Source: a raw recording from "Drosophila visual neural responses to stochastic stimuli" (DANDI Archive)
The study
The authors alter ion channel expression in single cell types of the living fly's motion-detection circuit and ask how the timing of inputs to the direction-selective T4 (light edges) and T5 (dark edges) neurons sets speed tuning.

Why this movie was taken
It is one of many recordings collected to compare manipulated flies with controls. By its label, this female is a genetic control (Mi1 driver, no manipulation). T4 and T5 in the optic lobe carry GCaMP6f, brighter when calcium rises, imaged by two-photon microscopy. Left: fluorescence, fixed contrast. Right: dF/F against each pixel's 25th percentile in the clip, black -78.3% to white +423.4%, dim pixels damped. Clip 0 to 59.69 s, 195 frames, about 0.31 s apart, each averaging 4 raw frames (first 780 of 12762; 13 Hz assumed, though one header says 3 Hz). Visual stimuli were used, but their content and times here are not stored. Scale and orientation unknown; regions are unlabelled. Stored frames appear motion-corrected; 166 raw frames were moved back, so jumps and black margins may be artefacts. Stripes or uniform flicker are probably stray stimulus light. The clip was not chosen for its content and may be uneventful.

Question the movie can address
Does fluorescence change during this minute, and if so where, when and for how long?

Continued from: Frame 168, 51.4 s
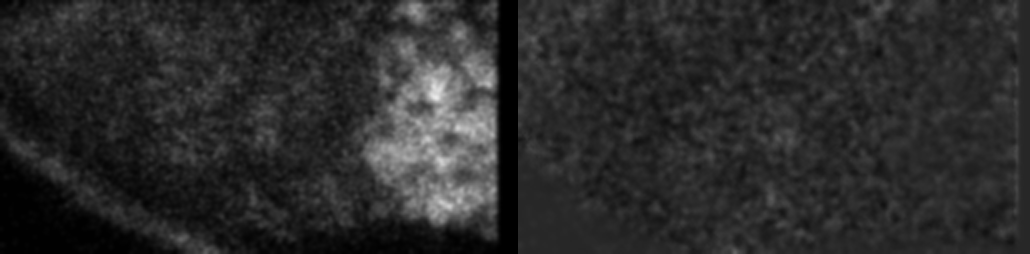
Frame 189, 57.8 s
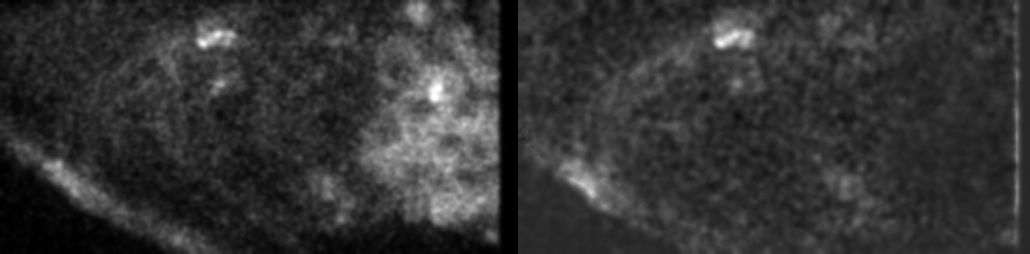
T4/T5 neurites stay mostly at rest until about 56 s, then enter a fifth bout of calcium activity. One small group toward the dense mass responds briefly at 53.5 s and is quiet by 54.8 s, probably to weak or local drive. From 56.3 s calcium rises in the band, first at the stretch nearer the mass, and the peak slides away from the mass while growing to more than three times baseline by 57.5 to 57.8 s. The mass holds its pattern, so movement is unlikely to explain this. By 57.8 s a compact group across the dim territory from the band is intensely bright, and a weak cluster lies beside the mass. The same band sequence and nearly the same groups opened the first bout about 48 s earlier.

Light from outside the tissue, low since 49 s, rises again from about 56 s. The band has now joined the three bouts that came as the light rose and neither of the two that came as it fell. Its neurites therefore probably prefer light edges. T4 dendrites, which lie together in one medulla stratum (PMC4496578), would fit, although the neuropil cannot be named from these frames. The dim territory responds in every bout, as expected where T4 and T5 terminals share layers.

The faint arcs return too, and slight movement may sharpen some of this pattern.

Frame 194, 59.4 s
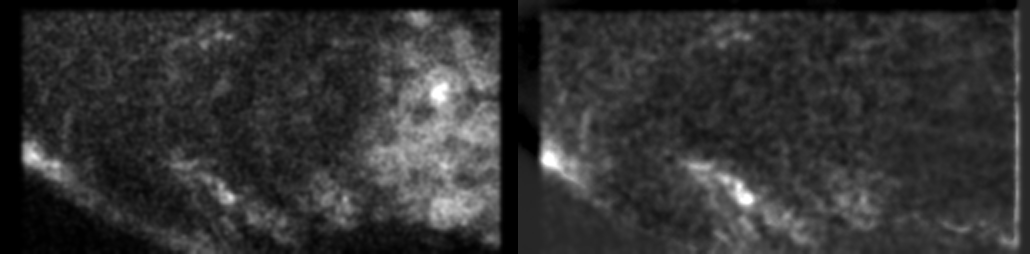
T4/T5 activity moves from the group across the dim territory to neurites near the band, repeating the first bout almost step by step. From 58.2 to 58.5 s the first group's calcium extends along an arc while its peak weakens. Both are faint by 59.4 s, a pace that fits clearance plus GCaMP6f decay. A strand beside the band is barely raised at 58.8 s, beaded at 59.1 s, and by 59.4 s intensely active farther from the dense mass. A star-shaped cluster beside the mass peaks at 59.1 s, then dims. The band's activity shifts to its far end by 58.5 s and stays high there while the stretch nearer the mass fades.

The match with activity about 48 s earlier is close, strongest at 59.4 s against 11.4 s. Chance firing would not reproduce such an order, so the same stimulus has probably returned.

The mass's bright spot holds its place from 59.1 to 59.4 s, so sideways displacement cannot explain the strand's advance. The motion correction at 59.4 s also resembles the one in the first bout, so the fly may move with the stimulus.

This travel runs away from the mass, whereas the third bout ran toward it, with the band active both times. The band thus follows the probable brightening of the screen, not the direction of travel.

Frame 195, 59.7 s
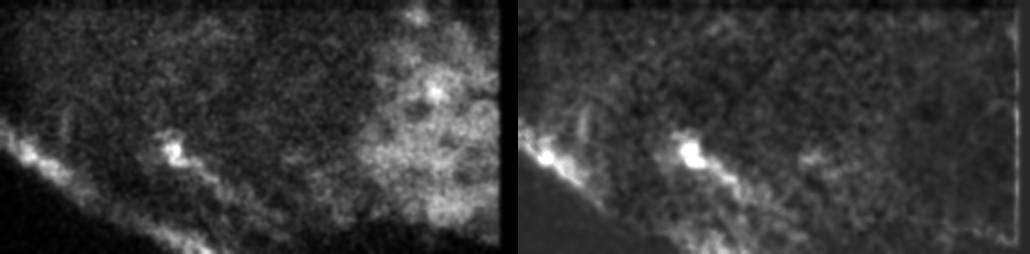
T4/T5 activity is still advancing along the strand beside the band when the clip ends. The most active site at 59.4 s has dimmed to a moderate tail by 59.7 s, while neurites farther from the dense mass, only modestly raised before, now form an intense two-lobed patch. This continues the earlier travel and fits neighbouring retinotopic cells taking over as calcium clears behind them. Calcium also stays high in the band's far end, and its stretch nearer the mass is rising again, while the star-shaped cluster beside the mass has nearly gone. The pattern is almost the one seen at 11.7 s, when the first bout was at the same stage.

The mass's bright spot moves far less than the strand's peak, so sideways displacement cannot explain the advance, although slight refocusing may sharpen the patch.

Over the minute, T4/T5 neurites show five main bouts of local, shifting calcium activity, each lasting several seconds or longer. Light from outside the tissue rises during the first, third and fifth and falls during the second and fourth, so these are probably responses to light and dark edges in turn. Activity runs away from the mass in the first, second and fifth and toward the tissue margin or the mass in the third and fourth. The directions of the edges in visual space remain unknown.

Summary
T4 (light edges) and T5 (dark edges) neurons compare inputs from neighbouring points in visual space and carry direction signals to the lobula plate. Calcium entering active cells brightens GCaMP6f. In this unmanipulated Mi1-driver control, a few neurites are active in the first two seconds. After a rest, five main bouts of local calcium activity begin near 8.6, 21.5, 32.0, 45.5 and 56.3 s.

In each bout, small groups of neurites rise, often several-fold, and fade as others take over along one route through the dim territory. The first, second and fifth run away from the dense mass; the third and fourth run the other way. The fifth repeats the first about 48 s later, almost frame for frame. The mass, probably cell bodies, rises by at most about 30% on average.

Light from outside the tissue, probably stray stimulus light, rises about threefold during bouts one and three, is rising in bout five, and falls back during bouts two and four. Light and dark edges crossing a retinotopic map are therefore the likely drive. The brain shifts during most bouts and may alter fine detail.

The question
Mostly answered. Fluorescence changes strongly in neurites of the dim territory and bordering band, from near-uniform rest at 0.0 s to local signals at 12.3, 24.0, 36.0 and 59.7 s. Individual patches usually last from under one second to a few seconds; bouts last several seconds, the first about twelve if its lingering group is included. The dense mass moves far less than the activity travels, the pattern recurs, and three other control flies show activity bouts near the same times, so most changes are probably real, stimulus-locked calcium rises. If the 3 Hz header is right, all durations are about four times longer. Cell type and the direction of motion in visual space are not shown directly.

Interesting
1. The band rises several-fold in the three bouts with rising light but stays near baseline in the two with falling light; a similar band in another control fly does much the same. It may be T4 dendrites in medulla stratum M10 (PMC4496578). Moderate confidence; label T4 or T5 alone and align the full recording to the stimulus log.

2. The order of activity reverses after the second bout and returns in the fifth. A light then a dark edge moving one way, then both moving back, would do this. Moderate confidence; the log, mapped receptive fields and edges of known direction would test it. Because the brain also shifts with each bout, image volumes with a calcium-independent red marker.

3. One forked group stays raised from about 13 to 20 s, and a chain of neurites active at 18 to 20 s returns at 37 s, both while the screen is probably steadily bright. Some cells may be driven by sustained light; slow calcium clearance or a bright process in focus could also explain the forked group. Low to moderate confidence; vary how long the screen stays bright after the edge and compare with voltage imaging.

